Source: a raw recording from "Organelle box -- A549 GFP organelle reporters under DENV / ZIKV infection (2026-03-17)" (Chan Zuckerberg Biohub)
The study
Live A549 human lung adenocarcinoma cells, each well carrying one GFP-tagged organelle marker (NPM1, H2BC21, ACTB, SLC3A2 or G3BP1), were imaged in 3D every 6 h on a spinning-disk confocal in two uninfected wells, a Dengue-virus well and a Zika-virus well.

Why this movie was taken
It is one of nine G3BP1 fields from the Zika well (D5), part of a systematic collection to be compared with Dengue (C5) and uninfected (A5, B5) fields; it was not chosen for any event. Left: GFP-tagged G3BP1, a marker for stress granules, as a maximum projection that may not span the cells' whole depth (gamma 0.7, fixed contrast; the brightest parts can saturate). Right: label-free phase, one plane, reconstructed from brightfield. Five frames, at 0, 6, 12, 18 and 24 h after the first; filming began a few hours after virus was added, exact delay and dose not given. 0.353 µm per pixel. No channel reports which cells are infected. Cells can move, divide or detach unseen between frames; bleaching, drift and focus are uncorrected. Fields of one well may overlap and are not independent replicates.

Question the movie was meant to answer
In a well given Zika virus, do the distribution of G3BP1 and the appearance of the cells change over 24 h, and if so, in which cells and when?

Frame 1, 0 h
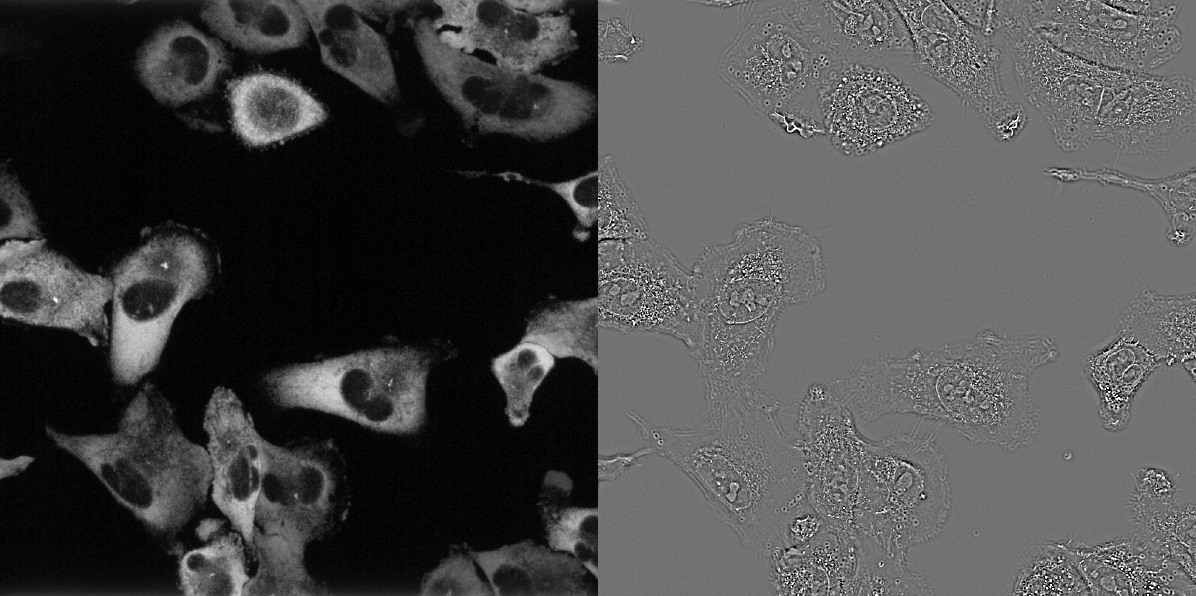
G3BP1 is an RNA-binding protein that normally stays dispersed in the cytoplasm. When translation initiation stalls, for instance after PKR senses double-stranded viral RNA, mRNAs released from ribosomes bind G3BP1 and condense with it into stress granules. Zika virus replicates on remodelled ER near the nucleus, so it could trigger this response. In other work it often blunts granule assembly and co-opts G3BP1, so a diffuse signal cannot be read as absence of infection. The experiment asks which outcome these A549 cells show, and whether they stay healthy.

At this point, a few hours after virus was added, the cells look largely unstressed. G3BP1 fills the cytoplasm smoothly and leaves the nuclei dark, and its level varies from cell to cell. A few cells hold one or a few compact G3BP1 spots. In the close-up, one cluster sits beside the nucleus in a dimmer zone, probably the Golgi-centrosome region where organelles exclude cytosol. This is unlike the many scattered granules of a full stress response; the spots could be small condensates or aggregates of tagged protein.

Most cells are spread with thin lamellae, intact nuclei and clear nucleoli. One brighter, compact cell near the top has signal across its nuclear area, probably because thicker cytoplasm overlies the nucleus in projection.

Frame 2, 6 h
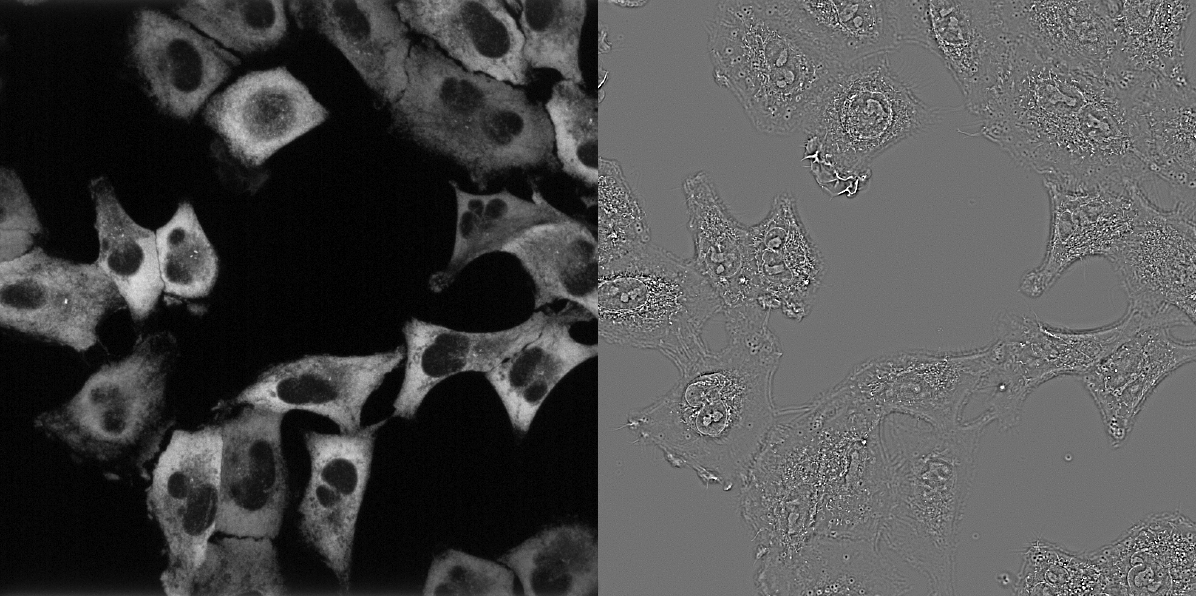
The cells are mainly migrating and making contacts, with no sign yet of a stress-granule response. G3BP1 remains smoothly dispersed in nearly every cell, so the movie gives no evidence of the mass mRNA condensation that follows a strong block in translation. That fits uninfected cells, early infection or viral suppression of granules equally well.

The compact spots are still few and still lie in the dimmer zone beside the nucleus, as in both cells of the pair at left. Their persistence without spread favours a standing structure or tagged-protein aggregate over a growing stress response. That pair occupies the place of a single cell, so it could be two daughters or a newly arrived neighbour; the division itself was not seen.

Lower cells have packed together along straight borders, and many keep lobed or multiple nuclei, already present at 0 h. The bright cell near the top still shows signal over its nucleus, and a lower-left cell now has blurred nuclear edges, probably from overlying cytoplasm, although some nuclear G3BP1 is possible.

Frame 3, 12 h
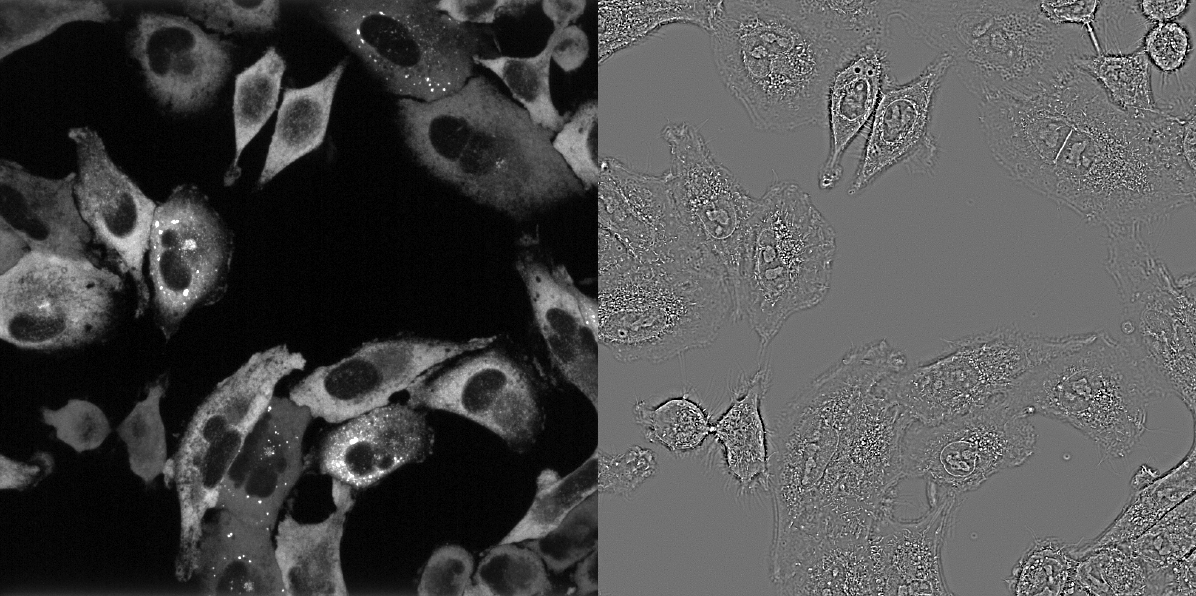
Some cells have now begun condensing G3BP1 into many granules, while their neighbours keep it dispersed. The right-hand cell of the left pair shows the switch: at 6 h it held a few tiny spots, and now it has large condensates around its nuclei plus a cluster in the same perinuclear zone. Similar foci fill a bright lower cell, two dim lower cells, one at the top and one cut by the right edge, so the response does not simply follow G3BP1 level.

This fits stress-granule assembly after stalled initiation, with PKR sensing viral RNA as one route. In A549 cells, however, double-stranded RNA typically activates RNase L, which yields smaller, rounder G3BP1 bodies without PKR or eIF2α phosphorylation (PMC7008361). Most foci here are compact and about 1 µm across, too close to the resolution limit to separate the two by shape, and infection is not reported. Granule-bearing cells remain spread, with intact nuclei.

Division apparently continues: a thin bridge joins two small cells where the blurred-nucleus cell lay, and two spindle-shaped cells replace the bright upper cell, probably daughters, although neither mitosis was seen.

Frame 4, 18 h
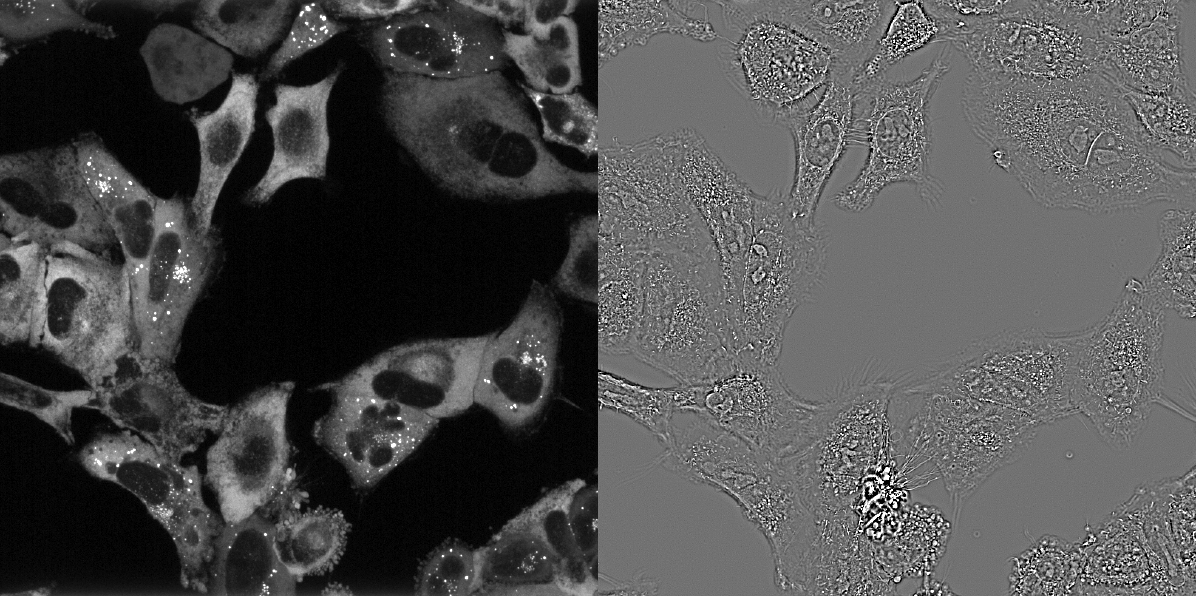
More cells now condense G3BP1, about twice as many as at 12 h, and in several the granules gather beside the nucleus. In the left pair, the left-hand cell has acquired a cluster, but about 10 µm from its nucleus, in the organelle-rich arm; its partner keeps a tight one near the nucleus. In the granular cell at the top, scattered spots now lie mainly by the nucleus. Dynein-driven transport toward the centrosome could concentrate granules in such places; aggregates or lysosomal accumulation of tagged protein remain possible. Six-hour sampling cannot tell lasting granules from repeated assembly.

The response stays patchy: the two spindle cells and the large binucleate cell remain diffuse. This fits unequal stages of infection, still unconfirmed, or unequal stress sensitivity. A dim lower-left cell instead shows hazy G3BP1 in the hollow of a curved nucleus.

Some cells now look unhealthy. In the lower group, dense, vesicular remains suggest one death; the shrunken, blebbing cell beside them still retains G3BP1, so its membrane may be intact. At upper left, a compact cell has lost its nuclear exclusion of G3BP1, probably through mitotic entry, injury or overlying cytoplasm. Most granule-bearing cells remain spread with intact nuclei, so condensation does not immediately mean death.

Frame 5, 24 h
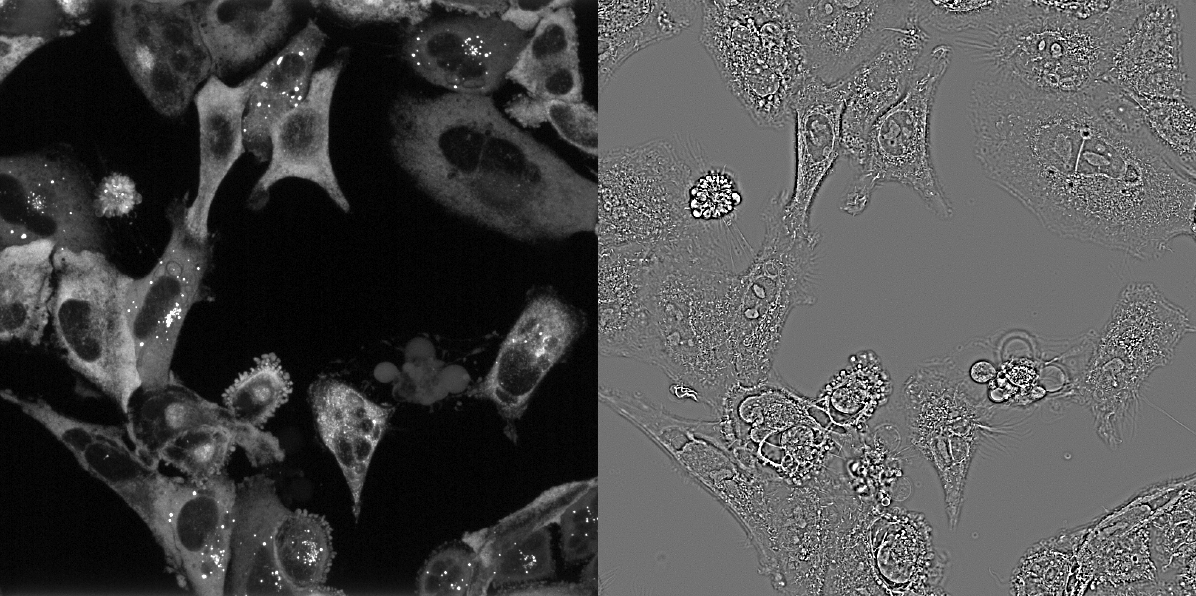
Cells are now dying, while others are only starting to condense G3BP1 or hold it in a new form. The granule-bearing left-hand cell of the left pair is gone; a rounded, blebbing body with bright foci lies in its place, probably that cell. Its partner survives with a tight perinuclear cluster, and the dim far-left cell, nearly free of foci at 18 h, now holds about twenty. In the lower-right group, ballooned, G3BP1-poor remains occupy the binucleate cell's place, suggesting membrane failure. The multinucleate neighbour has contracted, and its discrete granules have given way to mottled signal. The blebbing cell of the lower group apparently persists, now with bright clustered granules, so blebbing had not led to quick lysis.

Three lower-left cells, some blebbing, hold a rounded G3BP1-rich mass beside the nucleus, and the upper-left cell has one too. In A549 cells, Zika can gather its ER replication vesicles at the centrosome in an aggresome-like body (PMC13288479). G3BP1 colocalised with viral double-stranded RNA in Huh7 cells (PMC6613768) but was not enriched at replication sites in A549 cells (PMC10830107), so these masses may mark advanced infection or simply collapsed cytoplasm.

The spindle and large binucleate cells stay diffuse. The upper-left cell has spread with dark nuclei again, so its loss of nuclear exclusion was reversible, but its new mass and vesicular bulges leave its health uncertain. Infection as the cause still needs a viral marker.

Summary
G3BP1 reports whether RNA and its binding proteins are condensing into granules. At 0 and 6 h nearly all cells kept it dispersed in the cytoplasm, with only a few perinuclear spots, while they spread and migrated. By 12 h about six cells held many condensates beside diffuse neighbours. By 18 h roughly twice as many did, and in several the condensates lay mainly beside the nucleus, perhaps through dynein transport. This fits stress granules assembled after PKR senses viral RNA, or the smaller G3BP1 bodies that RNase L produces in A549 cells (PMC7008361); no frame shows PKR or RNase L activity, eIF2α phosphorylation or infection.

Condensation was compatible with survival: one cell of the left pair stayed spread with granules from 12 to 24 h. Blebbing and remains were clear at 18 h and more widespread at 24 h, when a blebbing body replaced that cell's granular partner. New cells were still becoming granular at 24 h, and some lower-left cells and the upper-left cell then held rounded juxtanuclear G3BP1 masses. The spindle cells and large upper binucleate cell stayed diffuse, so the response remained uneven.

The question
This movie answers partly. G3BP1 distribution clearly changes: it is largely diffuse at 0 and 6 h, granular in some cells at 12 h and in more at 18 h, with granules, juxtanuclear masses and mottled signal at 24 h. Cell appearance worsens later, with blebbing and remains from 18 h. The changing cells include bright and dim ones, single- and multinucleate, so G3BP1 level does not predict the response.

Two other Zika fields show the same rise from 12 h. In three uninfected fields filmed on the same schedule, cells kept their sparse perinuclear spots and filled the space, and only one cell, at 12 h, was seen with many foci. Imaging or tag stress alone is therefore an unlikely cause, although fields of one well are not replicates. The movie cannot say which cells are infected, since Zika can suppress granules and diffuse cells may be infected too. Six-hour gaps leave onset and some identities uncertain.

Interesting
1. Hazy juxtanuclear G3BP1 may precede some of the 24 h masses. A dim lower-left cell has haze in the hollow of its nucleus at 18 h, and a rounded mass lies in that place at 24 h. Haze is not a reliable forerunner: the far-left cell with haze at 12 and 18 h is diffuse at 24 h, and the hazy lower binucleate cell apparently died. An aggresome-like replication centre or normal organelle crowding could explain it. Confidence: low. Test: stain double-stranded RNA, NS3, vimentin, ER and Golgi.

2. Death may take two routes. A granular cell apparently became a compact blebbing body, whereas the lower binucleate cell, with few granules, apparently left ballooned, G3BP1-poor remains. These could be apoptosis and lytic or vacuolating death. Confidence: moderate for the shapes, low for mechanism. Test: minute-scale imaging with caspase and membrane-integrity dyes, with caspase inhibition.

3. The upper-left cell loses nuclear exclusion of G3BP1 at 18 h and has several dark nuclear profiles and a juxtanuclear mass at 24 h. Mitosis without cytokinesis could explain the nuclei, but it already looked multinucleate or lobed at 12 h, and thick overlying cytoplasm is possible. Confidence: low. Test: faster imaging with histone and nuclear-envelope markers, in infected and uninfected wells.

